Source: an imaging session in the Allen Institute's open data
# A motor cortex neuron that bursts before licking and goes quiet during it

A thirsty mouse was given control of a water port through one neuron in its motor cortex. Whenever the neuron was active, the port slid closer. The chosen cell turned out to have an awkward property: it tended to burst just before the mouse began to lick, and then stayed almost silent for as long as the licking lasted. When the mouse started licking early, the port slowed to a crawl, and occasionally time ran out a fraction of a millimetre short of the water.

Over 26 minutes the neuron's burst rate rose by two thirds and its activity just before success doubled. That looks like learning. Yet the cell ended up about as active as it had been in a brief rest before the task, and the mouse was losing interest while the rise took place. The session shows how hard it is to tell voluntary control from a cell's ties to behaviour.

## The circuit and the task

Layer 2/3 of motor cortex receives input from sensory cortex and thalamus, is densely interconnected, and feeds the deeper layers that send commands to the brainstem and spinal cord. A brain-computer interface gives one of its cells, the conditioned neuron, a consequence chosen by the experimenter. In published work with this kind of task, mice raised that neuron's activity about 2.2-fold within 40 trials and succeeded more often, while most neighbours changed little (Daie and colleagues, 2026, bioRxiv preprint).

Here 33 hand-picked cells were imaged 58 times a second, 150 micrometres deep in the primary motor cortex of a nine-month-old female mouse. They carried the calcium indicator XCaMP-G, which brightens when a cell fires. The records do not establish which cell types were labelled or how much training the mouse had received. Unless stated otherwise, response sizes are percentages of a cell's baseline fluorescence.

After 100 seconds or so of recording at rest came 140 trials, described here in quarters of 35. Each began with a sound. Fluorescence above a fixed threshold then drove the port forward, and the port had ten seconds to cover 7 millimetres. If it arrived, a lick within two seconds released water. Licks registered only on contact, which was possible over the last 2 to 3 millimetres. At least three seconds after each trial ended, the port withdrew. It arrived on 119 trials, and the mouse drank on 111.

The conditioned neuron worked in sharp, discrete events. A typical isolated one doubled its fluorescence within a tenth of a second and fell halfway back in another fifth of a second. There were 617 during the task. They are called bursts here because their size suggests several spikes, although spikes were not recorded.

## One neuron, tied to the start of licking

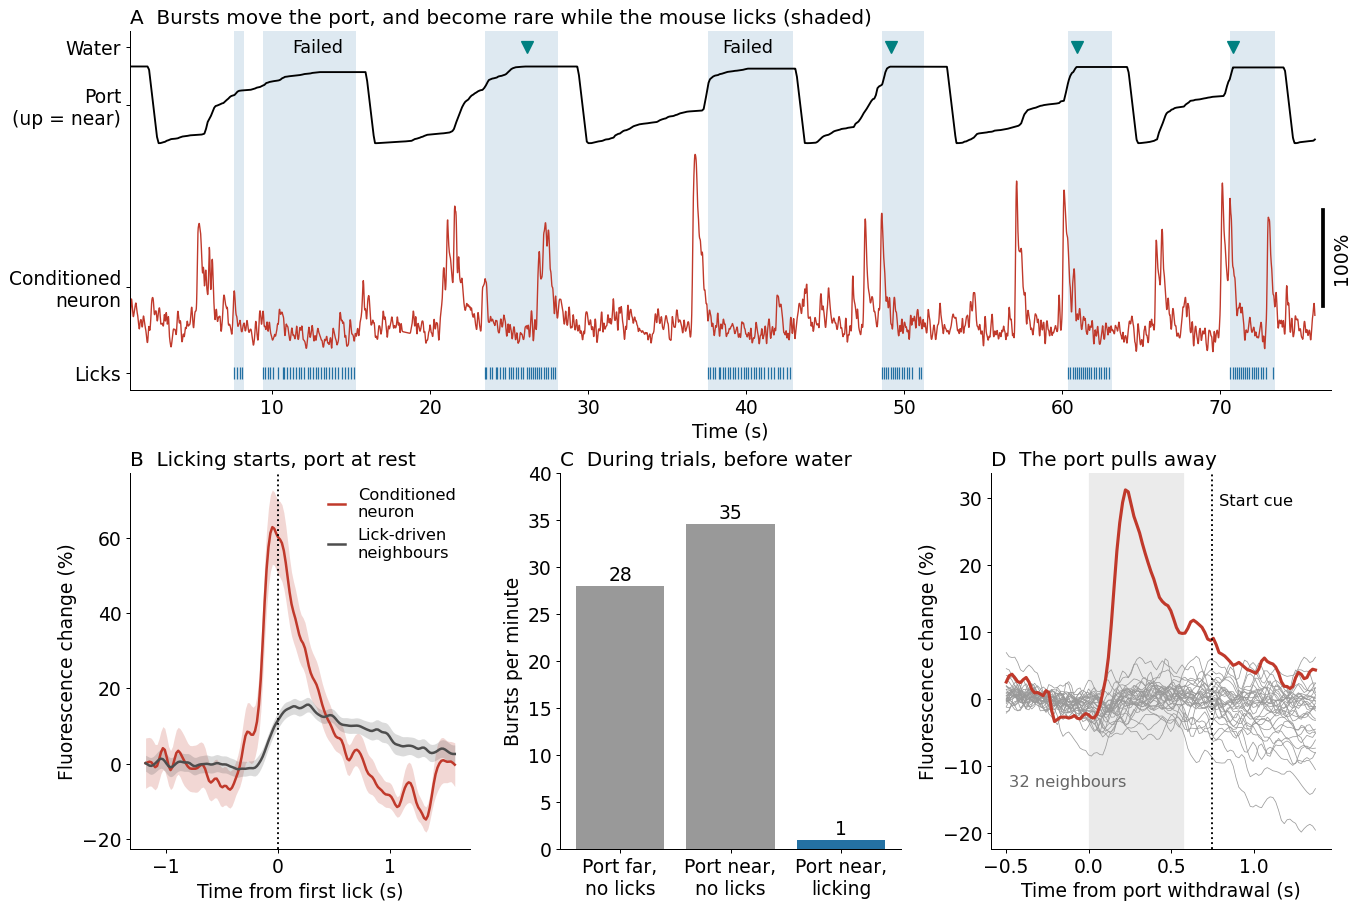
**The neuron bursts just before licking begins.** A burst came in the half second before 71% of the 160 bouts of licking. Much of this could be built into the task, since a burst brings the port within reach. But 31 bouts began while the port had been standing still for at least a second, and a burst preceded 22 of these too: again 71%, against 18% for comparable moments with a stationary port. The typical lead over the first tongue contact was 0.15 seconds. The neuron rose about 0.09 seconds ahead of its lick-responsive neighbours (panel B).

One rule of the task could inflate this figure, because after a success the port waited for the neuron to be quiet before withdrawing. In the first three seconds after a trial, when that rule did not apply, the link was weaker but still present: 6 of 13 bouts, against 15% by chance.

The neuron is not a simple lick command. With the port still and within reach, only about a quarter of its bursts were followed by a new bout, and it burst freely at rest before the task. The tongue also starts moving before it touches anything, so the burst may accompany the first movement rather than cause it. A reasonable guess is that the cell marks a transition from stillness to action, such as a sniff, a sweep of the whiskers or a shift of posture, which only sometimes ends in licking.

**Once licking is under way, the neuron nearly stops.** Across the session it burst 4.8 times a minute during licking and 28 times a minute otherwise. The contrast was starkest during trials, with the port near and no water yet delivered. There the rate was 35 a minute while the mouse held off and 1 a minute while it licked, just two bursts in 117 seconds (panel C). Neither water nor the nearness of the port explains the silence. Nor does exhaustion after the opening burst: the rate during licking was lower by more than half even when the last burst lay over four seconds back.

This cost time but seldom the reward. In the first 16 minutes, the port's final approach slowed from 1.2 to 0.4 millimetres a second during sustained licking. Even so, 76 of the 82 trials with early licking succeeded. In the other six, no further burst came and time ran out with the port 0.2 to 0.8 millimetres short. Panel A shows two of them. Later failures were of another kind: in 13 of 14 the mouse never touched the port, which usually ended more than 1.5 millimetres short.

The likely mechanism is that sustained movement recruits local inhibition, or withdraws the input that drives this cell. There is a precedent in whisker motor cortex, where about half of layer 2/3 neurons reduce their firing as whisking begins (Sreenivasan and colleagues, 2016, Neuron). Calcium imaging cannot separate added inhibition from lost excitation.

**The neuron answers the departing port but not the start cue.** When the port pulled away, the cell burst within a fifth-of-a-second window on 42 of 139 occasions, or 30%. The same window at random times caught a burst 8% of the time, and at equally quiet moments 9%. The median delay was 0.13 seconds, and half of these bursts fell between 0.10 and 0.16 seconds. The average response was 24%, while no neighbour rose by more than 4% (panel D). That selectivity argues against a jolt to the image. The sound that opened each trial was followed by a burst 9% of the time, no more than chance, although the published protocol deliberately picks cells with weak cue responses.

The withdrawal response seems to obey the same gate as the cell's other bursts. It appeared on 2 of 21 withdrawals when the mouse had just been licking and on 34% of the others. Over the session it waxed and waned, appearing on 49%, 14%, 37% and 21% of withdrawals in successive quarters. It was less convincing after failed trials, at 4 of 21.

The short, consistent delay suggests a sensory trigger, perhaps the port brushing past the whiskers or the noise of its motor, or else a quick orienting movement. Whisker sensory cortex is known to excite layer 2/3 of whisker motor cortex at short latency (Sreenivasan and colleagues). Whatever its source, this response came about 0.6 seconds before the trial opened, and it brought no measurable gain in the speed of that trial.

## Why the rise in activity may not be learning

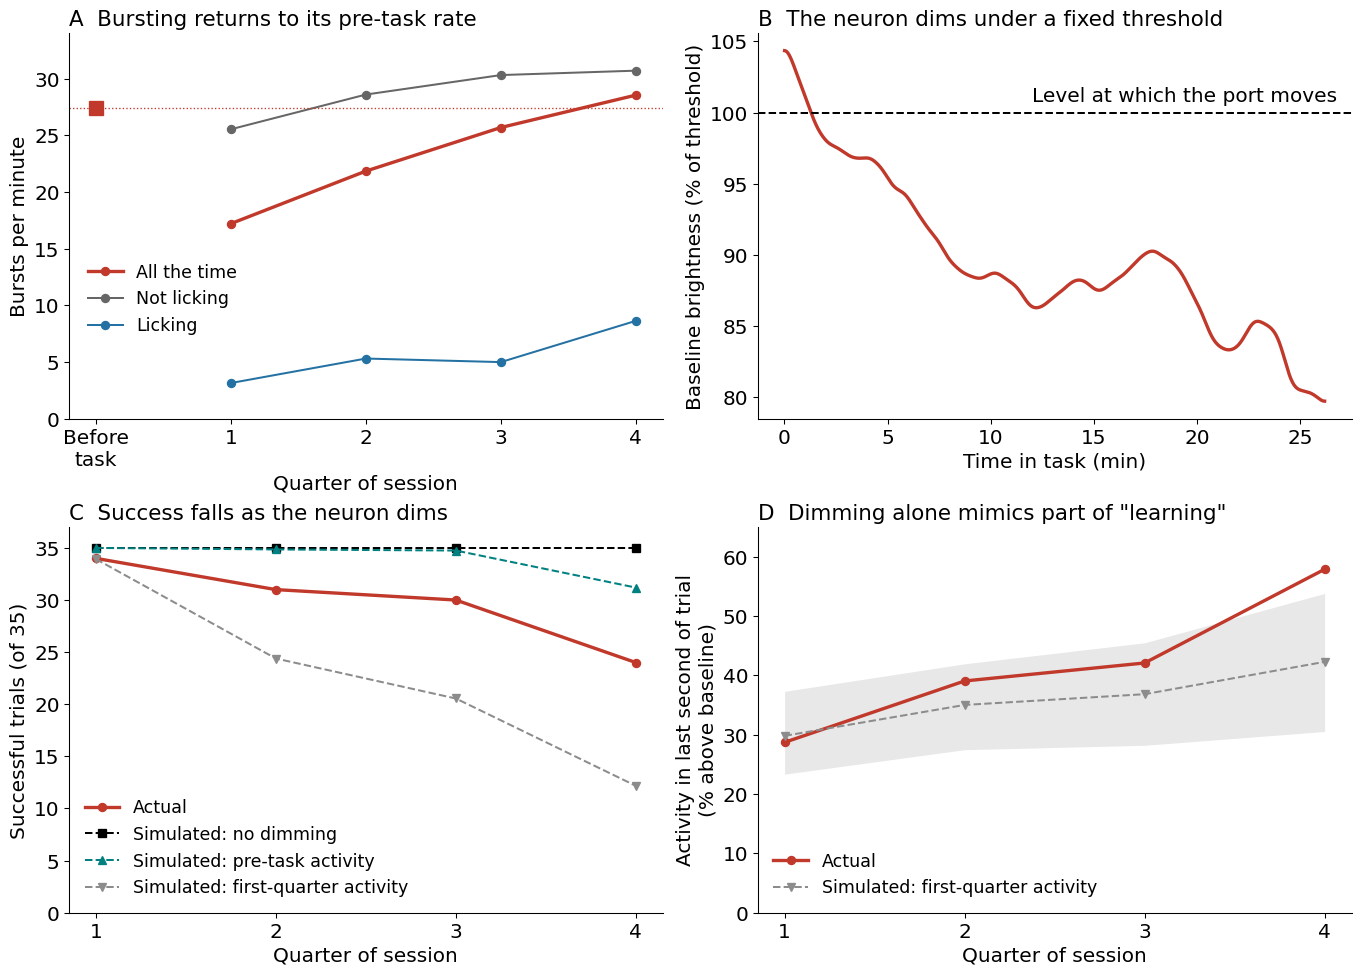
**The neuron's activity rises to about its resting rate.** Its rate climbed from 17 bursts a minute in the first quarter to 22, 26 and finally 29. Isolated bursts kept about the same size. Its average activity grew more than that of all but two of its 32 neighbours, measured against each cell's own variability. But before the task it had already been bursting 27 times a minute (panel A). That short sample, compatible with 20 to 36 a minute, suggests an early dip followed by recovery.

Less licking explains at most about half of the rise. Licking filled 37% of the first quarter and 10% of the last, and outside it the rate rose only from 26 to 31 a minute. But most bouts also opened with a burst, which largely offset the silence that followed. If that burst is counted as part of the bout, the decline in licking explains about a tenth of the rise or less. Nor did trials with less licking have more bursts once the slow trend was removed.

The extra bursts were poorly aimed. Between trials, when they could earn nothing, their rate doubled from 16 to 32 a minute. Within trials it went from 18 to 26. With licking set aside, the neuron burst about as often between trials as within them over the whole session. Had the trials started at random moments, the same signal would have brought the port home about 115 times, with a chance range of 107 to 123. The real count was 119.

The neuron thus became more active in general. It may have been recovering as an aroused mouse settled, but a learned increase that ignores trial timing would look much the same.

**A dimming cell made the task harder and mimicked part of a learning curve.** Despite the extra bursts, successes fell from 34 of 35 trials in the first quarter to 24 in the last, and the median trial lengthened from 5.3 to 7.5 seconds. The neuron's baseline brightness had dropped by 24% from start to finish, while the threshold stayed put (panel B). Most neighbours dimmed as well, probably through some mix of bleaching and slow tissue movement. The port's sensitivity was also turned down by 8% halfway through.

The baseline began slightly above threshold, and in the first quarter noise and small events between bursts would have carried the port home in about ten seconds. By the last quarter they would have needed 22. In a simulation of the port, the neuron's real activity on an undimmed baseline wins all 140 trials. With the dimming left in, first-quarter activity wins only 12 of the last 35, so the rise in bursting did protect the mouse's income. Activity copied from the rest period wins about 31, more than the mouse achieved (panel C). The simulation is slightly generous, awarding the real activity 128 successes rather than 119.

Dimming also changes which moments count as success. When small fluctuations can no longer finish a trial, trials must end on a burst. Activity in the last second before success rose from 29% to 58%, resembling the published sign of learning, though over 140 trials rather than 40. Unchanging first-quarter activity, played through the same hardening task, yields a rise from 30% to 42% (panel D, with the spread of simulations in grey). About two fifths of the doubling therefore requires no change in the neuron at all. This says nothing against learning in other sessions, where success improved.

## What the neighbours do

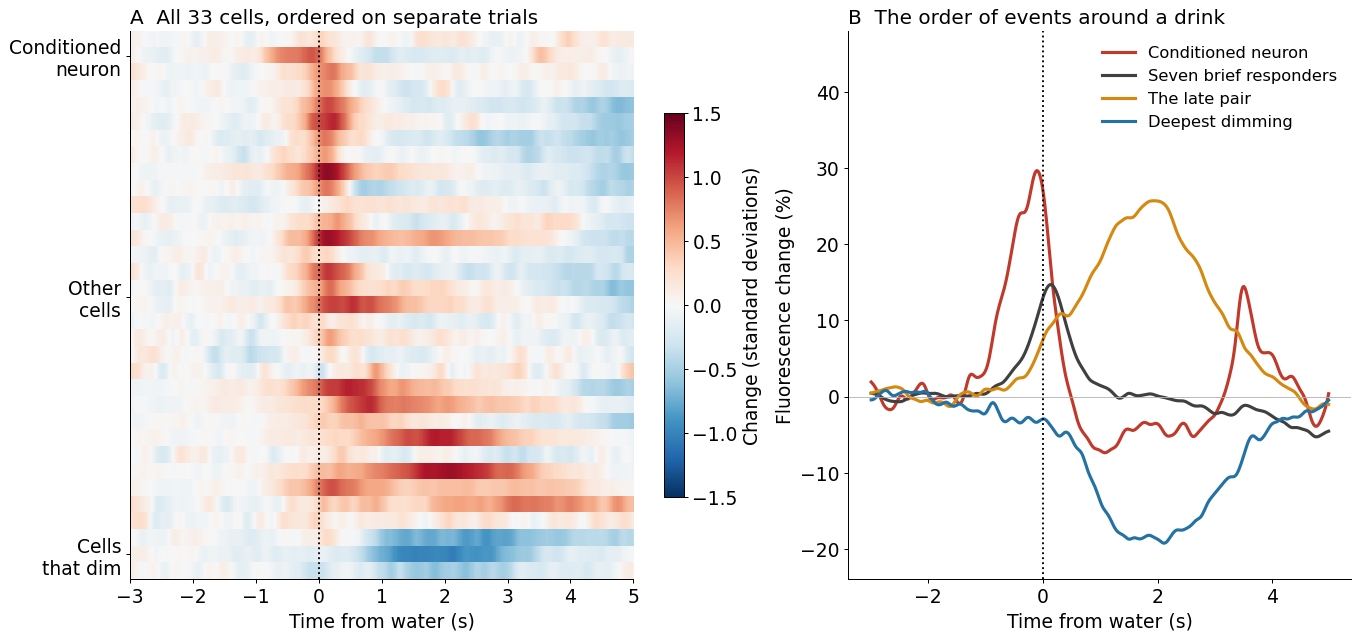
**Licking clearly recruits about a third of the neighbours, and a few cells then dim.** Of the 32, 27 brightened in the first half second of a bout, beyond what shifted timings produce. Thirteen rose by at least 10%, and the strongest by 57%. Only 8 to 13 stood out from the brightening shared across the field, so the rest may be glow from surrounding axons and dendrites. The brain shifted by about a micrometre during licking, but allowing for the measured movement left most of the typical large response intact. The start cue excited none of the cells detectably.

Around each drink, activity followed an order that repeated across separate sets of trials. The conditioned neuron came first, as the task requires. A brief wave through many neighbours peaked about 0.2 seconds after the water. Seven cells were raised 1.5 to 3 seconds later, among them a closely coupled pair that peaked at nearly two seconds, about when licking stopped. The conditioned neuron's second peak in the figure, at 3.5 seconds, is its response to the departing port.

Cells that fluctuated together at rest also did so during trials, with a correlation of 0.80 between the two patterns of pairwise coupling. The conditioned neuron stood largely apart, with a median correlation to its neighbours of only 0.09. Drinking probably engages existing groups of cells that share input about movements of the mouth and body.

Three cells went the other way, falling by 18%, 9% and 4% and reaching their lowest point about two seconds after water. The deepest dip occurred on 87% of drinks, was as large during long bouts of dry licking, and did not shrink over the session. These may be steadily firing cells that are inhibited during movement. However, the deepest dip took about a second to develop after the first lick, which also fits a widening blood vessel shading the cell. Such shadows can rival real calcium signals (Yogesh and colleagues, 2025, eLife). The missing bursts of the conditioned neuron are much firmer evidence of suppression than these slow dips.

## The circuit changes as the mouse loses interest

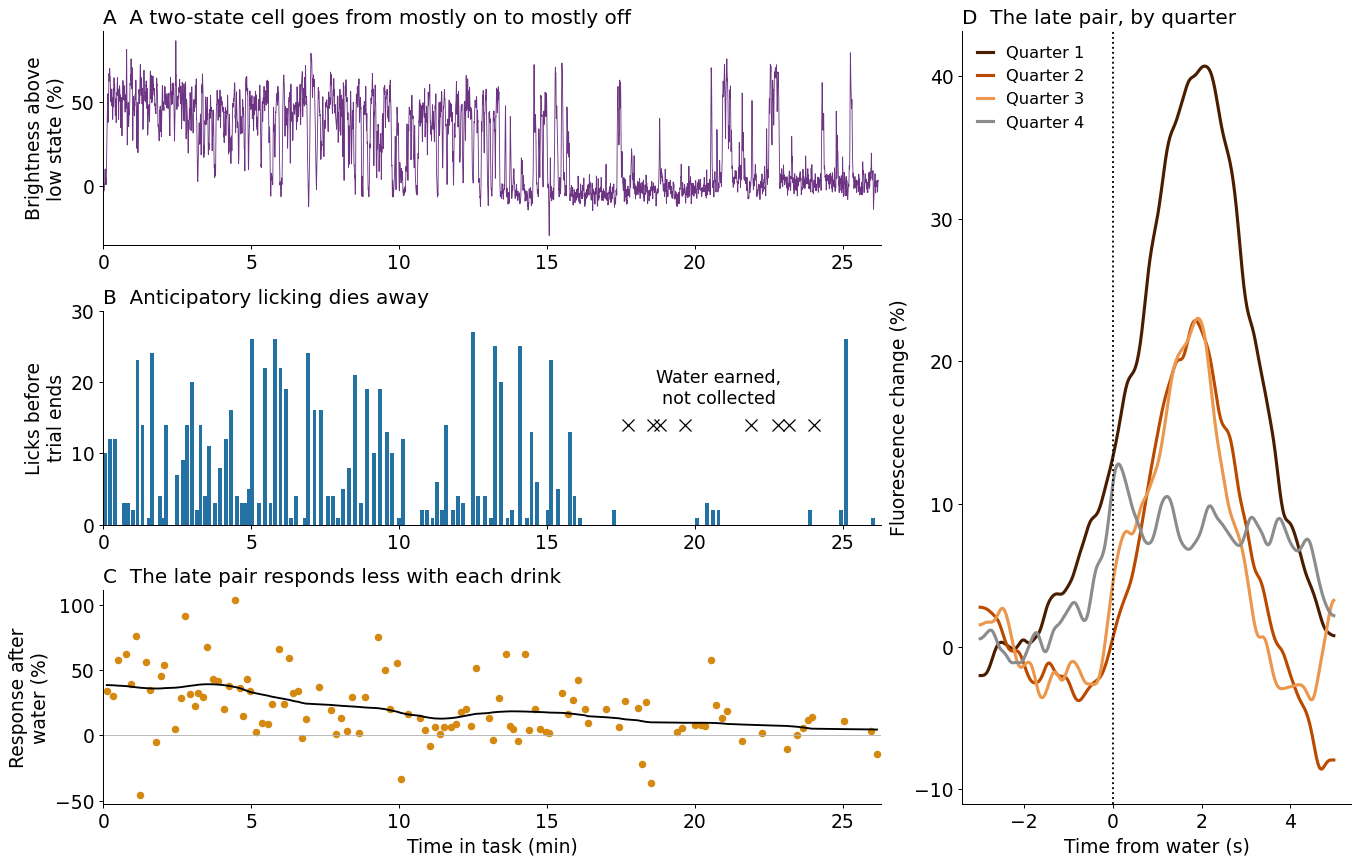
**Some cells withdraw from the task while others keep responding.** The mouse licked in anticipation on 34 of the first 35 trials and on 8 of the last 35. After the seventeenth minute it left eight earned rewards uncollected. Satiety is the obvious explanation, though thirst was not measured.

The late-peaking pair's response to water fell from 36% in the first quarter to 18% in the second, when the mouse still collected every reward, and to 9% in the last. Licking after each drop fell only from about 13 licks to 11. Whole rewarded bouts halved, from 3.3 to 1.5 seconds, but the decline survived allowance for their length. The cells had not lost the ability to signal, since they produced equally large events late in the session, often far from any reward. Nor was the whole circuit fading: the neighbours' average response at the start of rewarded licking grew from 10% to 16%, partly because their baselines dimmed.

The pair responded more strongly to rewarded than to dry licking, but was also active at rest without water, so it is no pure reward detector. It may follow a movement that ends a drink, such as swallowing or adjusting the paws. Alternatively its input may carry the declining value of water, a signal known from the rat ventral pallidum (Ottenheimer and colleagues, 2020, Science Advances).

Another cell behaved like a switch, dwelling at one of two brightness levels about 45% apart. It switched on seven seconds into the task, around the first drink, and stayed on for 83% of the first 13 minutes. After minute 16, when anticipatory licking had all but ceased, it was on for 12% of the time. The image shifted by 3 to 4 micrometres over the same period. Yet at matched image positions the contrast remained, 83% against 24%, and the cell's late episodes reached full brightness.

It is tempting to call this an engagement cell. But being on did not foretell more licking from one trial to the next, and it was on for much of the rest period. Sustained firing tied to a posture or a level of arousal is the safer guess.

**The previous trial leaves little trace in the conditioned neuron.** It produced 1.3 bursts in the first three seconds of trials that followed a drink and 1.4 after trials without one. Its neighbours were somewhat more active at the start of trials that followed no water, at 18% above baseline against 13%. That difference survived allowance for time in the session, but was individually secure in only one cell. Fidgeting after a lost reward could produce it.

## What this session suggests

These results come from one mouse and a small, chosen set of cells, with licking as the only measured action. Within those limits, the conditioned neuron kept a clear role of its own: it burst as licking began, answered the departing port, and went quiet while licking lasted. The interface attached water to that cell, and the mouse's natural response to approaching water coincided with shutting it off. For such a neuron, the best strategy may be to hold off licking a little longer. Here the mouse did come to lick less, and the neuron did fire more, but the session cannot separate waning thirst from skill.

